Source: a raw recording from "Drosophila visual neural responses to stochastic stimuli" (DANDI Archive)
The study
The authors altered ion channel expression in single cell types of the fly motion-detection circuit, to ask how the timing of excitatory and inhibitory inputs bears on the speed tuning of the direction-selective neurons T4 (light edges) and T5 (dark edges).

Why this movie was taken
It is one of many recordings collected to compare T4 and T5 responses between manipulated and control flies. By its label (T4T5_GC6f_Mi1) this female is a genetic control: Mi1 driver, no manipulation. Two-photon imaging (930 nm) of the optic lobe in a living fly; T4 and T5 express GCaMP6f, brighter as calcium rises. Left: fluorescence, fixed contrast. Right: dF/F against each pixel's 25th percentile in this clip, from -32.2% (black) to +555.6% (white), dim pixels damped. The clip covers 0 to 59.69 s in 195 frames, about 0.31 s apart, each averaging 4 raw frames (raw frames 1-780 of 11199), so faster changes are blurred. Times assume the stated 13 Hz; the series header says 3 Hz, taken to be an error. Visual stimuli were used in the session, but what was shown here and when is not stored. The frames appear already motion-corrected, which can leave black margins and jumps; horizontal stripes or uniform flicker are probably stray stimulus light. Bleaching is not corrected. Scale and orientation are unknown.

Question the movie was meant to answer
Does calcium in T4 and T5 neurons of this control fly change during the clip and, if so, where and when?

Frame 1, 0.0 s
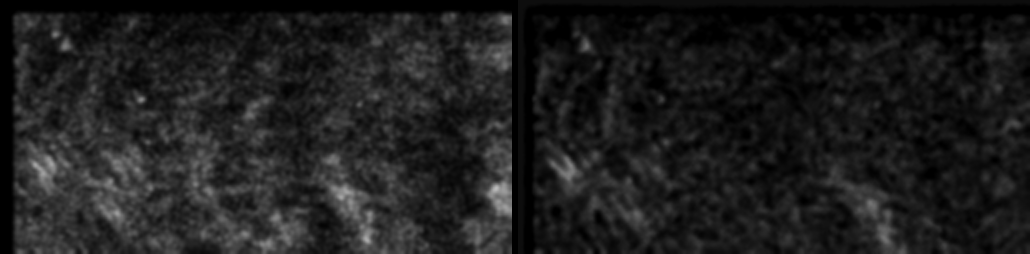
T4 and T5 are the first strongly direction-selective neurons in the fly's visual pathway. From other work, T4 dendrites in the medulla compare offset inputs about light edges: excitation from Mi1 and Tm3, inhibition from Mi4, C3, CT1 and glutamatergic Mi9. T5 does the equivalent for dark edges in the lobula, using Tm cells and CT1. Both send axons to the lobula plate, where four layers each receive terminals tuned to one of four motion directions. A preferred-direction edge depolarises the cell and opens voltage-gated calcium channels, and GCaMP6f brightens. The study changes channel expression in single cell types to shift input timing; this fly carries the Mi1 driver without a manipulation, so it shows the unaltered circuit.

At the start, most of the labelled neuropil is quiet, with dim, grainy fluorescence and near-zero dF/F. A few groups of processes are modestly above their own baseline: a finely streaked patch near one edge, probably neurites or terminals running in parallel, and a curved band farther across. These may hold calcium from recent or ongoing local input, although one frame cannot exclude a slight tissue shift. T4 cannot be separated from T5 here, nor can the layers be assigned.

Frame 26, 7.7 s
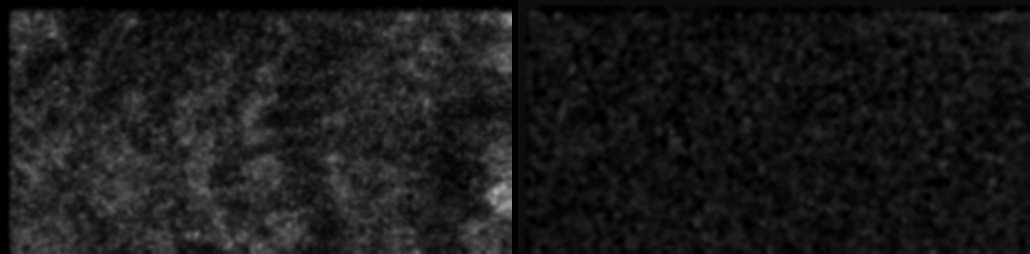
The T4 and T5 processes that were raised at the start take up still more calcium for one frame, then clear it, and the population falls quiet. At 0.3 s mean dF/F in the streaked patch nearly doubles as the activity extends along its parallel processes, and in the curved band the brightest signal passes to a spot at the near field border. Both have lost most of their dF/F by 1.2 s; a faint pair of spots elsewhere comes and goes between about 0.9 and 1.5 s, and by about 2.5 s no group rises clearly above the grain. A rise followed by so quick a fall fits brief local input, then calcium being pumped and buffered away, with GCaMP6f releasing it within a fraction of a second to about a second in other neurons. The tissue moves sideways by less than the width of a process over these frames, so lateral drift is unlikely, although a small change of focus remains possible.

The quiet probably means that no effective motion signal is reaching these cells, so their calcium channels stay mostly closed; whether the screen was blank or static is unknown. The neuropil's faint banding and the rounded structure at the far edge still fluoresce with almost no dF/F, so they reflect resting indicator signal rather than new activity.

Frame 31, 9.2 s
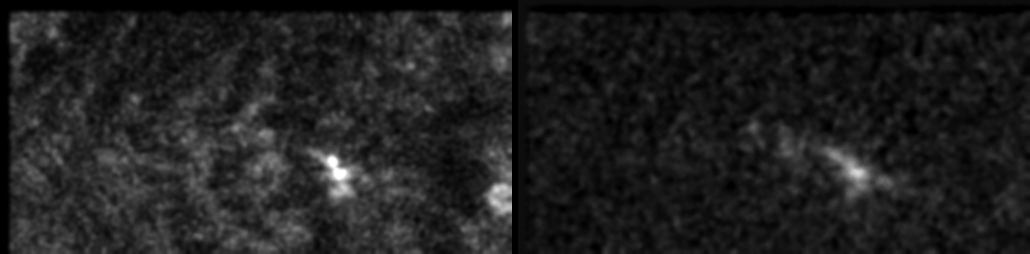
A small group of T4/T5 processes now takes up calcium strongly while the surrounding population stays quiet. These processes stay at baseline through 8.6 s and show at most a faint hint at 8.9 s. By 9.2 s they form an elongated streak with dF/F of several hundred percent, brightest at two adjacent spots, and a weaker patch extends from one end. Tissue movement or stray stimulus light is unlikely, because neighbouring neuropil keeps its position and brightness.

Such a steep, confined rise probably means that excitation reached a few neighbouring cells and opened their calcium channels. Since T4 and T5 are arranged retinotopically, a local edge moving in their preferred direction would activate just such a cluster; spontaneous activity is also possible. The bright spots may be axon terminals or swellings packed with channels, and the streak their connected neurites, but the layer and preferred direction cannot be read here. Averaging hides the true onset.

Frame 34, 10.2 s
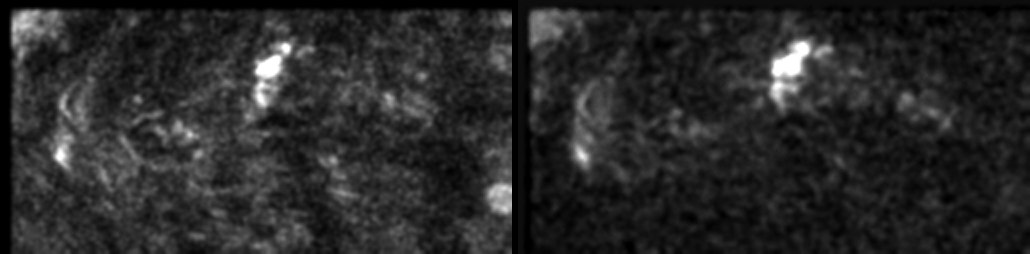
Calcium now rises in one group of T4/T5 processes after another, as if a stimulus were sweeping across their retinotopic map. As the first streak fades, nearly to baseline by 9.8 s, a beaded row and a branching group beside it light up at 9.5 s. The row has largely decayed by 10.2 s, while activity in the branching group shifts along it through adjacent processes and strengthens to the top of the dF/F range. A smaller, more distant patch peaks near 9.8 s, and curved, finely streaked processes near the edge fill more gradually, with a bright spot by 10.2 s.

This handover probably reflects neighbouring columns being excited in turn by a moving edge, each clearing its calcium once the edge has passed. It makes isolated spontaneous activity less likely. Tissue drift cannot explain it, since the rounded structure stays put. Nearly simultaneous separate groups could be dendrites and terminals, or different layers, viewing the same part of visual space; the stimulus and its direction remain unknown.

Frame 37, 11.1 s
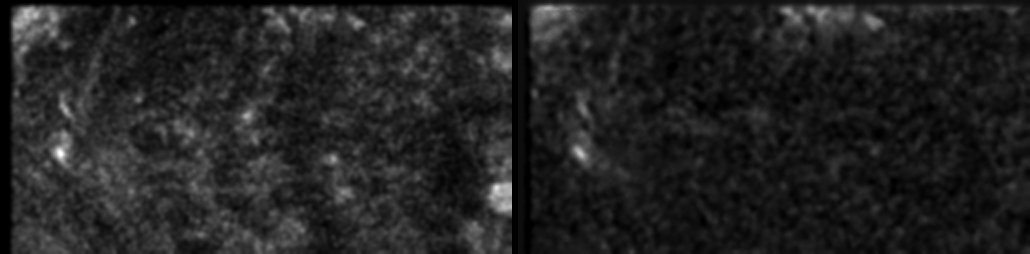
The wave of calcium runs on through neighbouring T4/T5 processes to the border of the imaged field, and those behind it clear quickly. The branching group that was at the top of the range at 10.2 s weakens by 10.5 s as a beaded row lights up beyond it. By 10.8 s the strongest signal is in two spots at the border, and at 11.1 s only a faint remnant is left there. The rounded structure barely moves, so this is activity rather than drift. The steady direction strengthens the case for an edge crossing adjacent columns, though the wave may have stopped or simply left the imaged area.

The curved, streaked processes behave differently: their bright spot stays raised and dims only slowly, while a thin neighbour flares at 10.5 s and fades. They may still be receiving input, or be a compartment that clears calcium more slowly. The smaller distant patch is back near baseline by 10.5 s.

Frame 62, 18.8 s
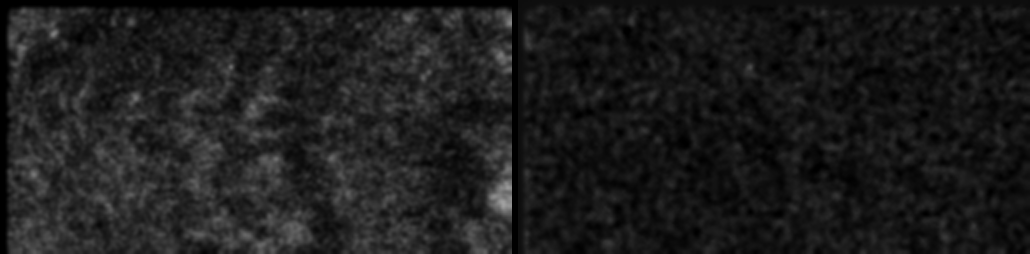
A second, slower rise in calcium now occurs in T4/T5 processes that the first sweep had already excited, and the population then falls silent. The beaded row that lit up at 9.5 s had cleared by about 11 s; it starts to fill again at 11.7 s, grows strongly from 12.9 s into a cluster with several bright spots, peaks between 13.5 and 14.2 s, is still clearly raised at 15.7 s and is nearly lost by 16.3 s. A weaker patch rises over the same period at the place where the first streak appeared. The curved, streaked processes near the edge are back at baseline by 12.3 s, and nothing stands out from 16.3 to 18.8 s.

This burst is mostly local recruitment rather than a sweep: its centre creeps only slightly inward over about two seconds, whereas the first wave moved farther than that between single frames. The same columns are therefore probably being driven again, by a slower, repeated or nearly stationary stimulus; overlapping cells of the other contrast type or another preferred direction could also respond at this place. The calcium stays raised for about four seconds, much longer than in the sweep, so slow clearance alone is an unlikely reason. The final quiet suggests that effective input stopped, while resting indicator fluorescence persists in the neuropil.

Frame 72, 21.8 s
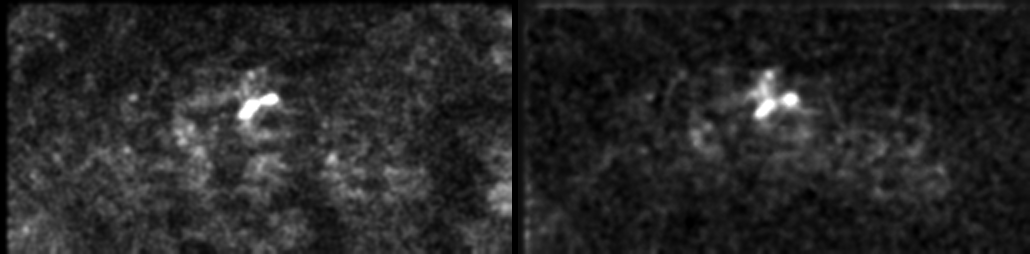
The T4/T5 population stays silent for about two more seconds, then calcium rises in one group and spreads from it through a broken band of neighbours to a far more intense cluster, all within about 0.6 s. At 20.9 s nothing exceeds the grain. At 21.2 s a short streak with two spots brightens modestly, at the place where the 9.2 s burst began. By 21.5 s activity has widened around the streak and filled a second branching group alongside it, with a faint patch beyond. By 21.8 s the streak has faded into a weak patch, while a compact cluster next to that branching group, and nearer the border that the first sweep reached, hits the top of the dF/F range at two adjacent spots, with a fainter beaded process attached and weak curved groups on both sides.

Because the intermediate groups bridge the streak and the cluster, one motion signal passing from column to column is likelier than separate local inputs. The intense spots are probably terminals or swellings with strong calcium entry; the weak surround may be partly driven cells or out-of-focus light. The rounded structure keeps its place and fluorescence, so drift or a focal change is unlikely to explain the signal.

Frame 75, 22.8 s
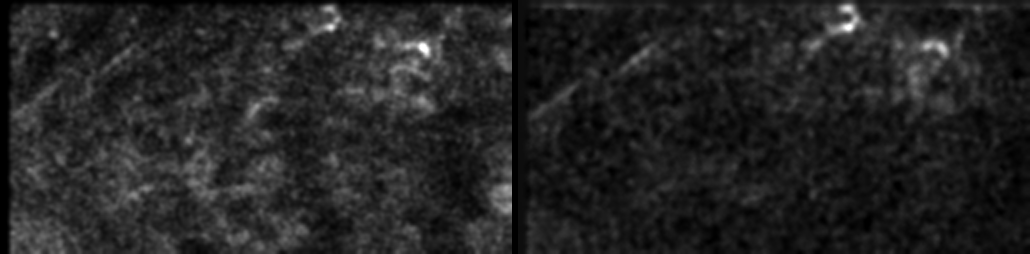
T4/T5 calcium passes on to new groups of processes while the first group clears. The intense cluster is still high at 22.2 s, having spread into the beaded processes beside it, then drops steeply by 22.5 s and is nearly at baseline by 22.8 s. A distant group starts as one small spot at 22.2 s and broadens at 22.5 s. By 22.8 s its peak has shifted toward the field border, and a hooked, beaded process lights up at that border.

Two separated groups shifting the same way together make unrelated spontaneous activity less likely. They are probably different compartments or layers seeing the same motion, although the gap between the cluster and the hook leaves separate inputs possible.

A long, straight, thin process, faint at 22.5 s, is clearly raised by 22.8 s. It may be an axon or fine neurite filling with calcium as its cell depolarises, but a slight focal shift could also bring such a thin process into view.

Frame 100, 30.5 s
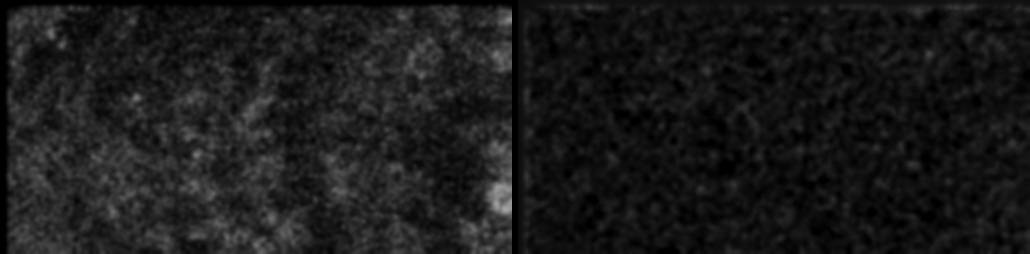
The wave of T4/T5 calcium takes its last step to the field border and clears, while one process lags behind the rest. By 23.1 s both the hooked process and the distant group have given way to bright spots at the border itself, the outermost swellings reached, so this burst runs outward as the first sweep did. The spots dim from 23.4 s and are nearly at baseline by about 24.3 s. The long, straight process follows a different course: it becomes brighter and thicker over part of its length and is strongest from about 23.4 to 24.0 s, with a faint continuation in line with it near the border. It has weakened by 25.2 s and is gone by 26.5 s. Because the rounded structure and resting neuropil keep much the same place and appearance, calcium now seems likelier than a focal shift, though a thin process could still drift out of focus.

The process may be an axon or neurite of cells outside the field that are driven later by the same motion, or a compartment that clears calcium more slowly. From 26.5 to 30.5 s no group stands out, as in the earlier pauses. Effective input has probably stopped or moved to columns outside this field.

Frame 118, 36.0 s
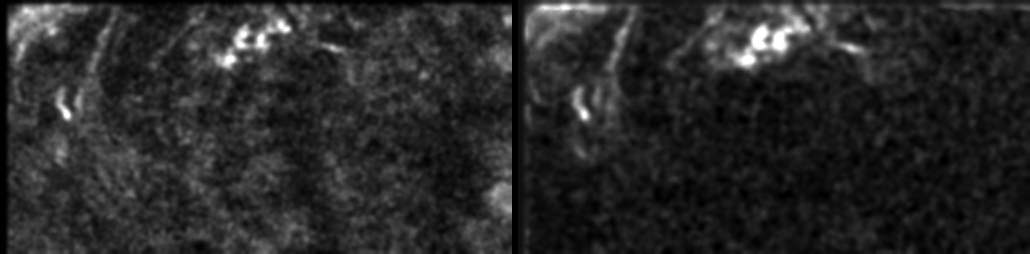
The T4/T5 population stays silent until about 34.2 s, then calcium rises in several groups in turn and one of them starts moving inward from the field border. A broad corner patch begins to fill at 34.2 s, is strongly raised by 34.8 s and peaks at 35.1 s, with a branching process running inward from it and a weaker patch far along the same border. As the corner starts to dim, a beaded cluster between these two appears at the border, faintly at 35.4 s and strongly at 35.7 s. By 36.0 s it has shifted inward and reaches the top of the dF/F range, the far patch has largely gone, and a short pair of processes, a long, straight neurite and a thin process beyond the cluster are also active.

The handover fits a motion signal reaching columns outside the field first and then those at its border, in the opposite direction to the outward sweeps near 10 and 22 s. The beads are probably terminals or swellings and the long process an axon or neurite. The wide spread suggests several compartments or layers driven together. The rounded structure and deeper neuropil remain at resting fluorescence, arguing against drift or stray light.

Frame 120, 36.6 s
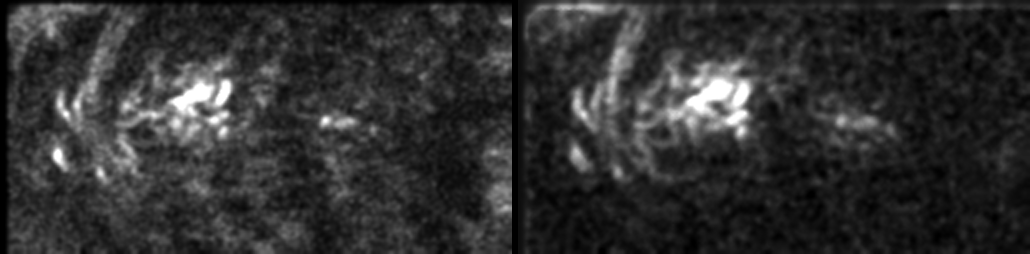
The calcium wave continues inward from the field border through T4/T5 processes, at a steady pace. The beaded cluster is reduced to a faint remnant by 36.3 s while an adjoining set of processes reaches the top of the dF/F range. By 36.6 s the peak has moved about as far again, and finely branched processes beside it have filled; the active area is now the largest yet in the clip. The thin process beyond the cluster fades as well, and a patch deeper in the field replaces it at 36.6 s. The short paired processes keep their place, so tissue drift cannot explain these shifts.

Two separated groups shifting inward together fit one edge exciting successive columns, probably seen in different compartments or layers.

Nearer the corner, activity builds without such a clear handover. The long neurite broadens, probably as parallel axons or neurites join it. A new spot beyond the paired processes persists from 36.3 s, so these cells may still be receiving input or clear calcium more slowly.

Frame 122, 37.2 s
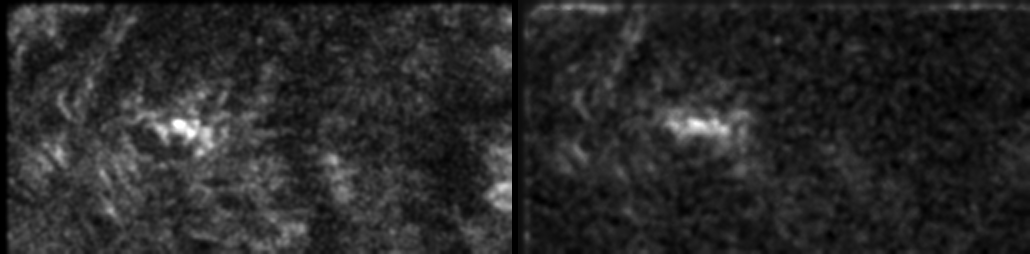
The calcium wave takes one more step inward through the T4/T5 processes, then slows and begins to clear within the imaged field. At 36.9 s the peak has passed from the processes that led at 36.6 s to an adjoining row of several intense, probably terminal, swellings, while the former leaders have dimmed. By 37.2 s this row is much weaker but in nearly the same place, and no group ahead of it has taken over. The deeper patch dims at 36.9 s and is nearly lost at 37.2 s, without a clear successor.

The long neurite bundle and the paired processes are still raised at 36.9 s and lose about half of that signal by 37.2 s. This shared decline suggests that excitation ended across the active columns, perhaps because the motion stopped or the edge left their receptive fields. The spot beyond the paired processes falls much less over the same step, so it either receives input for longer or clears calcium more slowly. The tissue barely moves sideways, and the stepwise handover would be hard to explain by a small focal shift.

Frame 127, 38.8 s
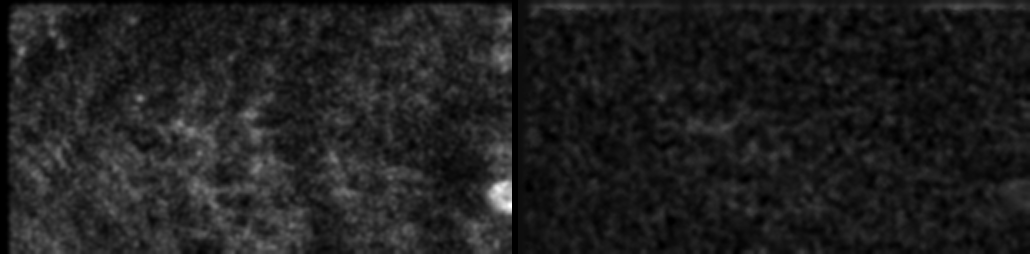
The T4/T5 processes finish clearing their calcium and the population falls quiet again. The inward row of swellings, still clearly raised at 37.2 s, dims in place by 37.5 s and is almost lost in the grain by 37.8 s, within about a second of its peak. No group farther in lights up, which supports the view that the wave ended inside the imaged field. The paired processes and the long neurite bundle leave only traces at 37.5 s and are at or near baseline by 38.2 s, while the spot beyond the pair trails them slightly.

This shared decline probably reflects calcium channels closing as excitation stops, followed by pumping, buffering and release of calcium from GCaMP6f. A faint thread along the former row at 38.5 and 38.8 s is residual signal rather than renewed activity.

The rounded structure now brightens by roughly a quarter, is strongest at 37.8 s, about a second after the wave peaked, and is declining by 38.8 s, with dF/F of only a few tens of percent. Since the tissue keeps its lateral position, this may be a weak, delayed calcium rise, perhaps in a cell body, although a change of focus cannot be ruled out.

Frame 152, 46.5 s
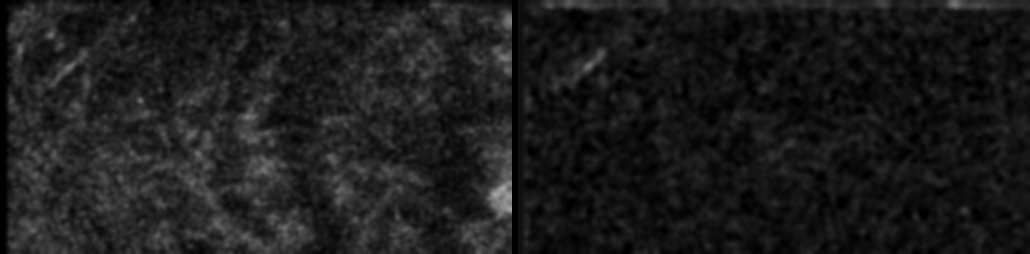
The T4/T5 population stays near rest for about seven seconds, then one thin, straight process near a corner of the field takes up calcium. The faint thread along the former row of swellings is lost in the grain by 41.2 s, and no group stands out in dF/F through 46.2 s, so effective excitation has probably been absent. At 46.5 s the process is modestly raised along its length, well below the peaks of earlier bursts, while the rest of the population stays at rest. It lies where the long, straight process was active at 23 to 25 s, so the same axon or neurite has probably been driven again.

It may carry depolarisation from a cell driven outside the field, or be the first sign of another motion signal, since earlier bursts also followed quiet periods. A single active process cannot show direction, and spontaneous activity is possible. The rounded structure has been back at its usual fluorescence since about 41 s and the tissue keeps its place, so nothing points to a shift at this moment, though such a fine process is sensitive to small changes of focus.

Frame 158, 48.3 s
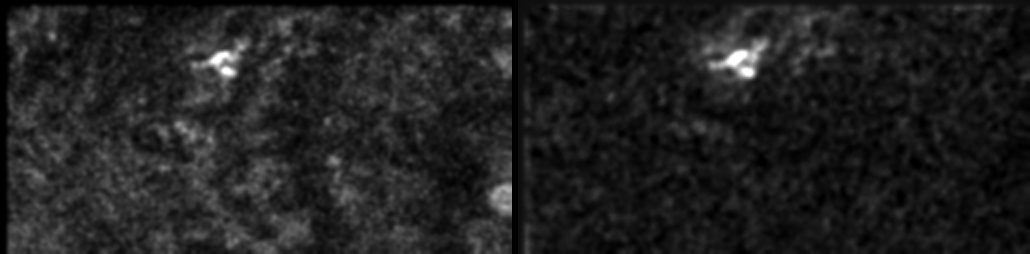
The thin process passes its peak and clears, and calcium then moves inward from the field border through a new group of T4/T5 processes. The thin process is strongest at 46.8 to 47.1 s, weakens by 47.4 s and is lost by 48.3 s; its smooth rise and fall, while the rounded structure keeps its place, fits calcium. A short segment roughly in line with it is active at 47.7 s, perhaps a neighbouring neurite.

The border processes are modestly raised by 47.7 s. By 48.0 s they hold a bright spot, with weaker branches leading inward. By 48.3 s that spot has faded, and the branches have become a compact cluster, probably of terminals or swellings, at the top of the dF/F range. A patch beside the cluster and another deeper in are weakly raised.

This handover fits a motion signal recruiting successive columns, as in the burst near 36 s. The thin process may belong to columns reached earlier, though separate input is possible.

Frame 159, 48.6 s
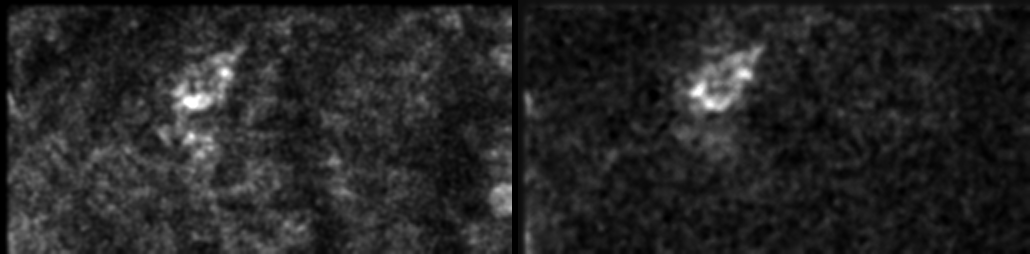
The calcium wave advances another step inward through the T4/T5 processes, spreading over more of them as its peak falls. The larger of the two intense swellings at 48.3 s is now only moderately raised, while two new spots and a curved process joining them have filled farther from the border. The smaller swelling stays active in nearly the same place, and the rounded structure has not moved, so new processes have been recruited rather than the tissue having shifted.

The overlap probably reflects successive columns whose responses outlast the step between frames, with GCaMP6f still reporting calcium in cells the motion signal has just passed. The lower peak may mean that each cell is driven less strongly, or that averaging caught the new ones partway through their rise.

The patch beside the cluster has faded, while the deeper patch stays weakly raised and perhaps shifts inward too, which would fit a second compartment or layer following the same motion. A faint sliver at a side border is too close to the image margin to interpret.

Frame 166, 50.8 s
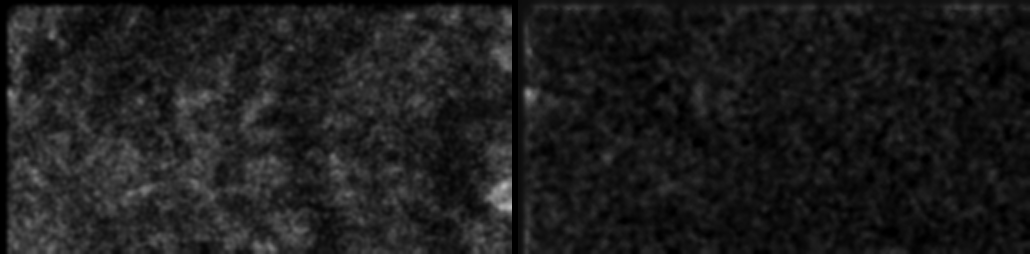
The calcium wave keeps moving inward through the T4/T5 processes but weakens with each step, then fades within the imaged field, as the burst near 36 s did. By 48.9 s the processes that led have dimmed, while a winding set just beyond them, ending in a new bright swelling, is strongly raised. By 49.2 s these have lost about half of their calcium signal and the active centre lies farther in. At 49.5 s only a weak patch deeper still remains, a faint trace of it lasts to 49.8 s, and the population is near rest from 50.2 s apart from a faint flicker where the winding set was. The loss probably reflects excitation ending as channels close and calcium is cleared.

A separate arched process across the field is weakly raised at 48.9 and 49.2 s and gone by 49.8 s, perhaps another layer or compartment driven by the same motion; a thin process on the other side of the winding set is faintly raised over the same interval.

A spot at the side border, which rose together with this wave, stays raised until 50.5 s and then begins to dim. The tissue hardly moves while it is lit, so prolonged calcium is likelier than a motion-correction effect, though its position at the margin leaves some doubt.

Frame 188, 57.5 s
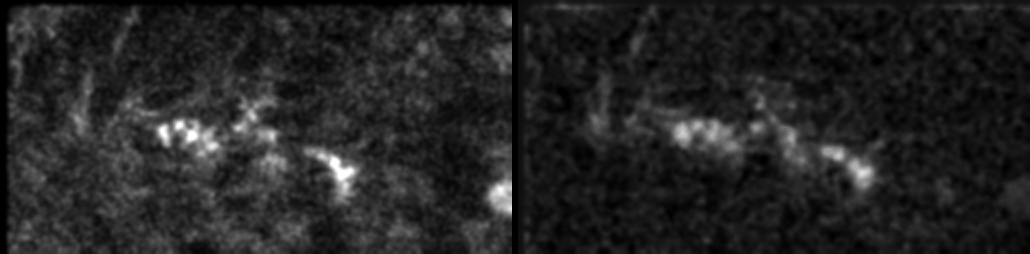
The T4/T5 population stays near rest for about six more seconds, then calcium rises in one streak and spreads within a single frame interval to a band of neighbours, as at the start of the 9.2 s sweep. Apart from a weak patch near 52 s, barely above the grain, and the fading spot at the side border, nothing stands out through 56.9 s. At 57.2 s one elongated streak is raised, at the place where the 9.2 s burst began. By 57.5 s three strongly raised groups form a broken band across the neuropil: the streak itself, now a curved, thick process, a branching process, and a compact cluster of swellings. Two thin, straight processes near the corner are modestly raised. The same groups were active in nearly the same order at 9.2 and 9.5 s, about 48 s earlier.

The swellings are probably terminals with strong calcium entry, and the thin processes axons or neurites. Because the streak leads and the other groups follow, columns crossed in quick succession are likelier than one simultaneous drive, although several layers or compartments may respond in parallel. The close repeat suggests the same stimulus has been shown again. The rounded structure is slightly brighter but keeps its place, so a shift cannot explain the intense groups.

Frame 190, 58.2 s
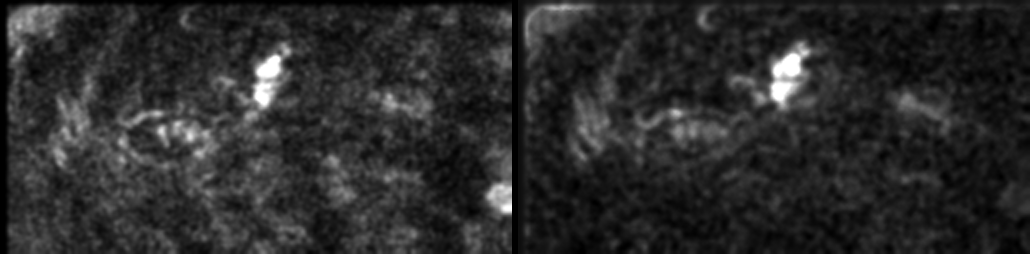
The T4/T5 calcium signal now moves from the broad band toward the field border that the first sweep reached. By 57.8 s the curved process has lost most of its calcium, and the branching group gives way to brighter spots nearer the border. By 58.2 s these are a compact pair of swellings, probably terminals, at the top of the dF/F range. A patch beyond the curved process brightens over the same interval, shifted in a similar direction. The rounded structure stays put, so one motion signal probably reaches successive columns, seen in separate layers or compartments.

The original cluster of swellings stays intense until 57.8 s, then fades as a thin, winding process beside it remains raised. This staggered clearing makes one simultaneous drive to the whole band less likely. Near the corner, one thin neurite gives way to several parallel ones, probably neighbouring axons or neurites recruited in turn. A corner patch also fills at 57.8 s. It was active in the same way near 10 and 35 s, and the tissue keeps its place, so this is probably calcium in a further compartment rather than an effect of the image margin.

